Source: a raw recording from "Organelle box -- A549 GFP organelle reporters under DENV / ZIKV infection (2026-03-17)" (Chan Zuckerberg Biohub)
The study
Live A549 human lung adenocarcinoma cells, each well carrying one GFP-tagged marker (NPM1, H2BC21, ACTB, SLC3A2 or G3BP1), were imaged in 3D every 6 h on an Andor Dragonfly spinning-disk confocal. Conditions were dengue virus, Zika virus and two uninfected wells.

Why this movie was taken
It is one field of an uninfected control well (B5), one of 17 uninfected G3BP1 fields (wells A5 and B5), for comparison with 9 dengue (C5) and 9 Zika (D5) fields. Left panel: GFP-tagged G3BP1, listed as a stress-granule marker, as a maximum projection that may not span the whole cell depth; gamma 0.7, fixed contrast, brightest parts may saturate. Right panel: label-free phase of the same field, one plane, reconstructed from brightfield. 0.353 µm per pixel. Five frames, at 0, 6, 12, 18 and 24 h after the first frame; cells can move, divide or detach unseen between them. No correction for bleaching, drift or focus was added. Predicted nucleus and membrane channels are not shown. The field was not chosen for what it shows; fields of one well may overlap and are not independent replicates.

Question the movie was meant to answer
Without virus, how are the G3BP1 signal's distribution and brightness, and the cells' number and shape, at each time point, and does anything change over 24 h?

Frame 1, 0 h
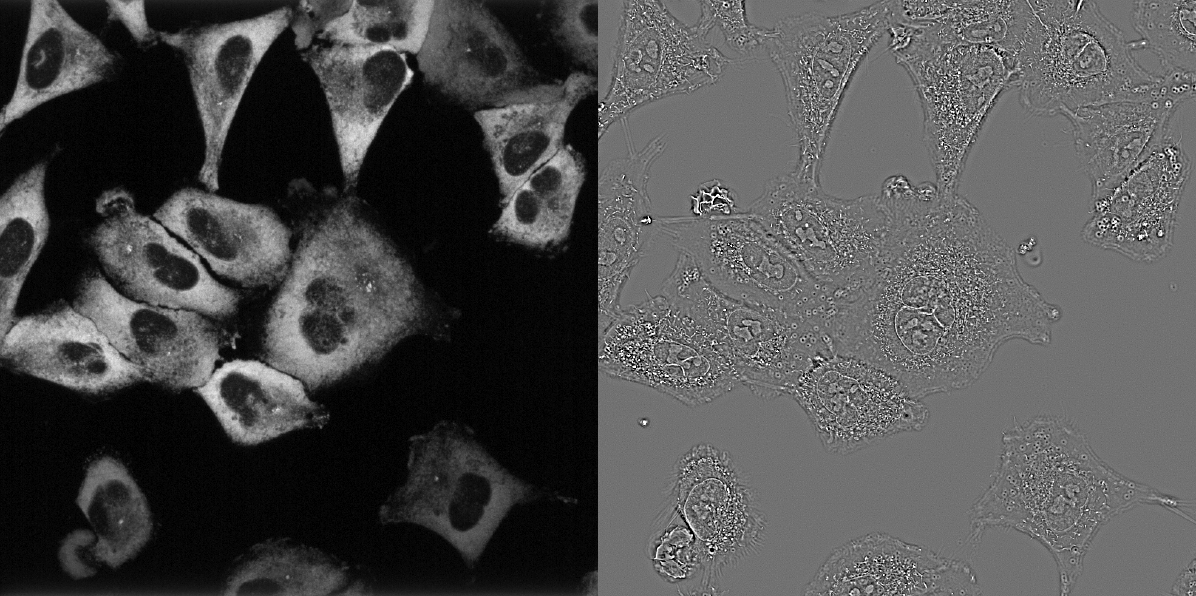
These A549 lung epithelial cells show no stress-granule response, with G3BP1 dispersed through the cytoplasm. G3BP1 is an RNA-binding protein. Other work shows that when translation initiation stalls, mRNA released from polysomes binds G3BP1 and drives it to condense with 40S subunits into stress granules (PMC10824102). While translation runs, it stays soluble. Dengue and Zika viruses are reported to interfere with this response (PMC6613768), so this uninfected well sets the baseline: how often granules form from culture and imaging alone, and how the cells grow and move over 24 h.

Here G3BP1 fills the cytoplasm almost evenly and is largely excluded from the nuclei. Somewhat under half the cells hold one or a few tiny specks, too few per cell to suggest a stress-granule response; they could be small spontaneous condensates or other aggregates. Brightness differs between neighbours, probably from both expression level and cell thickness, as the broad, flat cell beside the central island is dimmer, especially toward its thin margin, than some compact ones. That broad cell contains two apposed nuclei, suggesting it is binucleate.

The roughly twenty whole or partial cells are subconfluent and mostly well spread, some tapering into long processes, others packed in the island with narrow gaps between them. Phase shows intact nuclei with nucleoli and granular cytoplasm. A few small blebbed bodies may be dying cells or fragments.

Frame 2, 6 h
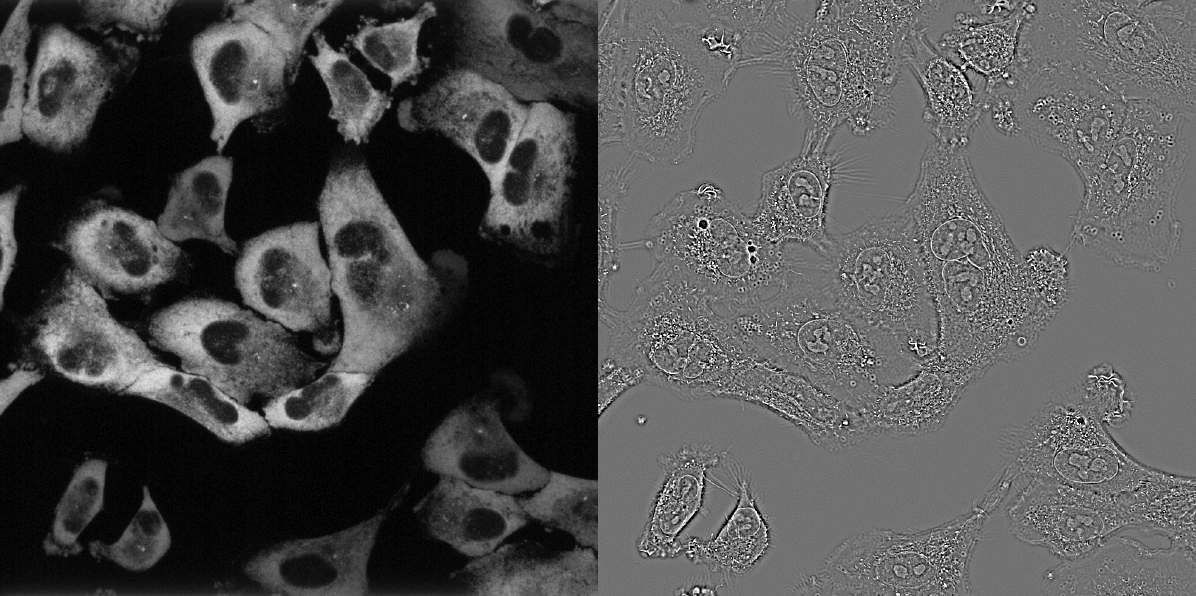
G3BP1 stays dispersed through the cytoplasm after 6 h, so without virus these cells show no sign of a widespread translation-arrest response. Small specks persist in several cells, a few of them clustered in the broad cell, but no cell has a field of granules. In one island cell, round gaps in the G3BP1 signal match sharp droplets in phase, so these are probably vacuoles or lipid droplets displacing cytosol.

The cells have both increased in number and reshaped. About a third more whole or partial cells are present. The small neighbouring pairs at the lower left and upper middle, some with retraction fibres, could be recent daughters, but no mitosis was captured; migration, or spreading of the earlier rounded body at the lower left, remains possible.

The tight island has loosened and rearranged, and a small, dimmer cell now sits beside it. The broad binucleate cell has kept its two apposed nuclei and drawn in, losing about a quarter of its projected area while becoming slightly brighter, as expected if thickness contributes to brightness.

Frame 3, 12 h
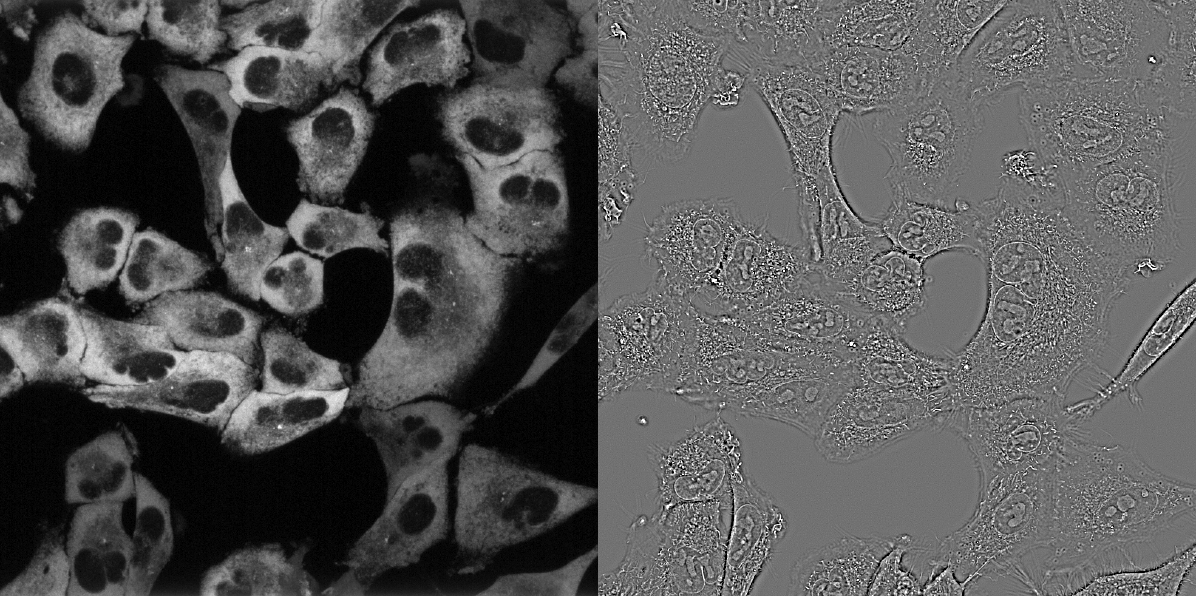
The culture is growing and closing its gaps while G3BP1 stays soluble, so the added cells bring no sign of a stress response. Roughly a third more whole or partial cells occupy the field. Two small, abutting cells now sit where the single droplet-bearing cell was, and another compact pair lies near the former place of a rounded island cell. Division is the likeliest source of both pairs, though mitosis fell between frames and migration could contribute.

The binucleate cell has kept both nuclei without dividing. It has spread broadly again and looks somewhat dimmer, supporting thickness as one cause of brightness differences. Its edge, like the neighbouring cells', forms a smooth concave arc around open substrate, probably actomyosin tension between adhesions. The dim small cell has apparently stretched into a long process.

G3BP1 still forms only isolated specks, plus a tiny perinuclear cluster in one cell, rather than granules throughout the cytoplasm.

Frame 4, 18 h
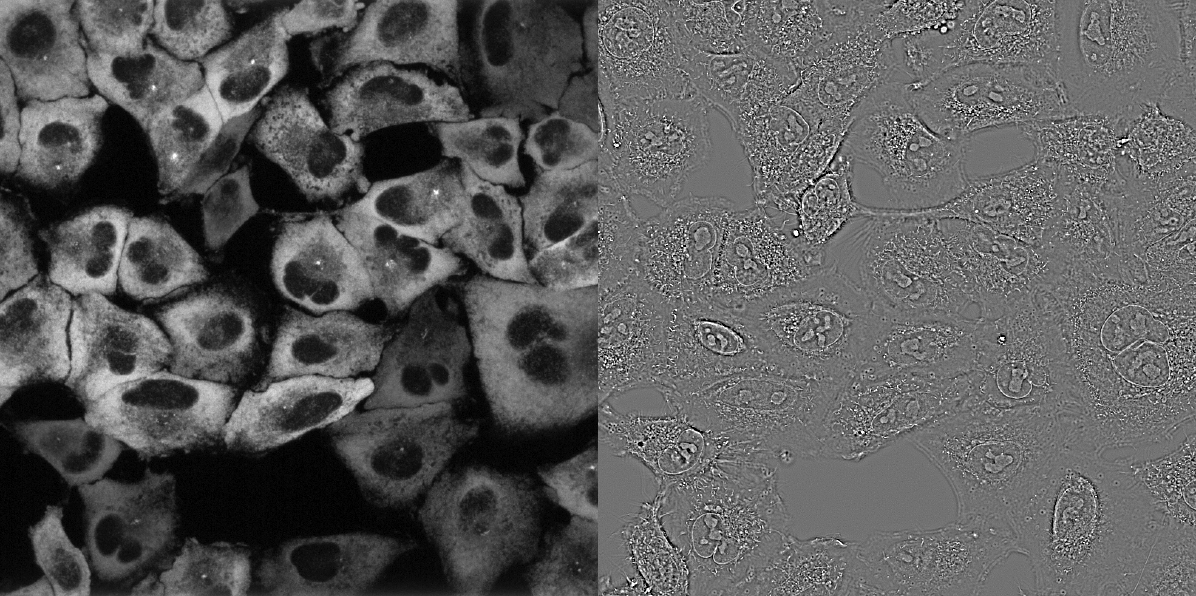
The culture is closing into a looser near-sheet, without a visible stress-granule response. About a quarter more whole or partial cells occupy the field, and the large gap beside the binucleate cell has filled. That cell has shifted about 50 µm toward the field's edge, both nuclei still apposed, while bright compact cells and a dim one occupy the space around its former position. Migration and spreading are clear contributors; division probably adds cells, though no mitosis is seen. The compact pair to the left of the former gap has stayed together and broadened, as expected of daughters growing after division. Where one stretched dim cell lay, two adjoining dim cells now sit; they could be its daughters sharing its low G3BP1 level, though arrival of another cell is possible.

G3BP1 remains mostly diffuse, but bright single specks or tiny clusters are now conspicuous beside the nucleus in several cells. Their one-per-cell, juxtanuclear position suggests a pericentrosomal aggregate or small condensate rather than scattered stress granules; G3BP1 alone cannot distinguish these. One upper cell has more small voids in its peripheral G3BP1, probably vesicles or lipid droplets displacing cytosol.

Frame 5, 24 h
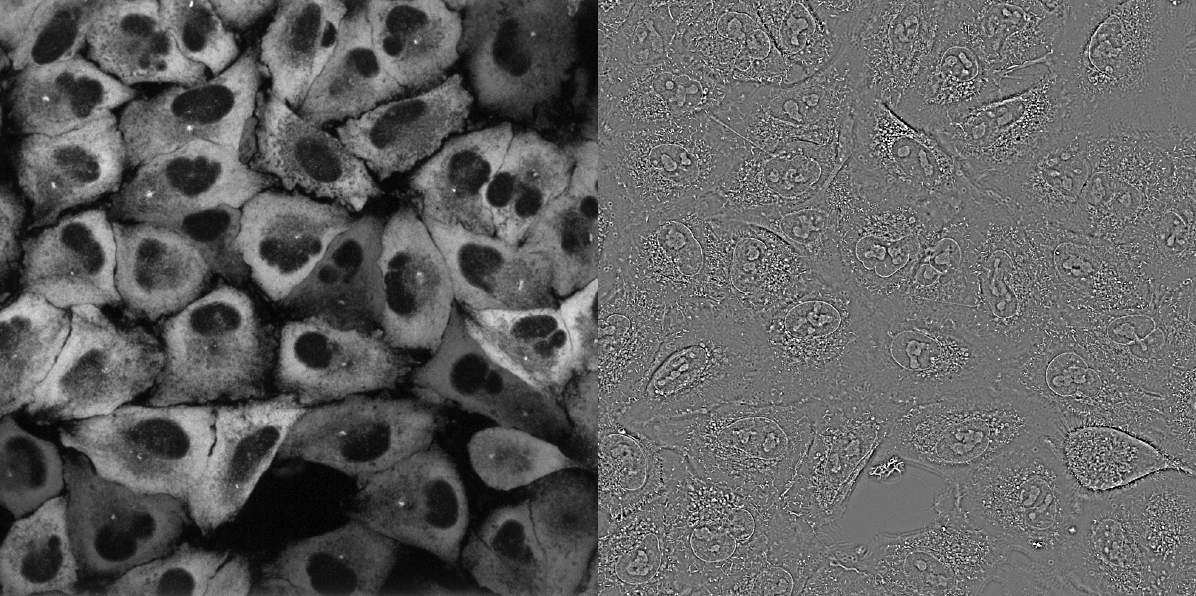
The uninfected culture reaches near-confluence mainly by spreading and rearranging, with G3BP1 still soluble. The number of cells in the field is nearly unchanged over this interval, so any division is roughly offset by cells leaving or being lost. Cells have closed the gaps in the upper half and left one sizeable opening below, and several have become more compact and polygonal against their neighbours. The compact pair to the left appears to remain together. The large binucleate cell is no longer identifiable: it was heading out of the field, though an unseen division cannot be excluded.

About half the cells now carry a compact G3BP1 speck, usually beside the nucleus, and some look double or elongated. A few cells that can probably be matched by nuclear shape and neighbours still have one. This favours a stable structure, perhaps pericentrosomal, over a transient stress response, but 6 h gaps cannot show that each speck is the same. The vacuolated upper cell keeps its peripheral voids.

At lower right, a smooth, teardrop-shaped cell with a strong phase edge and tapering tail has probably retracted and thickened. Its central G3BP1 dip is shallow and phase resolves no nucleus, so cytoplasm may overlie the nucleus; nuclear-envelope breakdown at mitotic entry is possible but not shown.

Over 24 h, cell number more than doubles and packing rises, but G3BP1 shows neither widespread granules nor an obvious field-wide brightness shift.

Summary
G3BP1 is an RNA-binding protein. Other work shows that it stays soluble during translation and condenses with untranslated mRNA and 40S subunits into stress granules when initiation stalls. In these uninfected A549 cells it remained mostly diffuse in the cytoplasm and low in the nuclei throughout. At 0 h about twenty whole or partial cells formed a loose island with spread or tapering neighbours. By 6 h the island had loosened, small cell pairs had appeared and about a third more cells were present. By 12 h compact abutting pairs and about a third more cells again suggested proliferation, although no mitosis was captured. At 18 h cells numbered about 46 and filled gaps by migrating and spreading. They reached near-confluence at 24 h with little further change in number, more than twice the starting count, many compact and polygonal against their neighbours. Small bright juxtanuclear specks became more conspicuous at 18 and 24 h, but no cell filled with granules. Growth and crowding therefore proceeded without a visible widespread stress-granule response.

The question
The movie answers this clearly for G3BP1 distribution in this field: it is diffuse at all five times, with only isolated specks or tiny clusters, more noticeable at 18 and 24 h. Cell number rises from about 20 to 27, 37, 46 and 46, and shapes shift from spread or tapered toward compact and polygonal, most visibly between 0 and 24 h. Brightness is answered only partly. Neighbours differ, but the median signal across cells changes by less than a tenth; thickness, bleaching and focus are uncontrolled. Division, migration and loss cannot be separated at 6 h intervals, and brief granules could be missed. One field cannot represent the uninfected wells: another uninfected field has a single cell filled with granules at 12 h, so the virus-free rate is low but not zero. Nor can it show how infection differs.

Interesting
First, about half the cells at 24 h carry bright G3BP1 specks, usually one or two beside the nucleus; similar specks occur in other uninfected fields. They could be pericentrosomal aggregates, small condensates or a tag effect. I am fairly confident of the position, but not of the identity or of each speck's persistence. Co-staining pericentrin, endogenous G3BP1 and poly(A) RNA, with 1,6-hexanediol and cycloheximide, would help.

Second, nuclei are often lobed or apparently paired, and the large binucleate cell kept two apposed nuclei from 0 to 18 h. This could reflect failed cytokinesis or fusion. Binucleation there is likely; elsewhere overlap is possible. Nuclear and membrane labels with imaging every few minutes would test it.

Third, dim and bright cells coexist side by side through 24 h. Expression probably differs beyond thickness, since even compact cells can be dim; confidence is moderate. One dim cell at 12 h was followed by two adjoining dim cells at 18 h, possibly daughters. Volume-normalised GFP, lineage tracking and arsenite challenge would show whether the level is inherited and alters granule assembly.

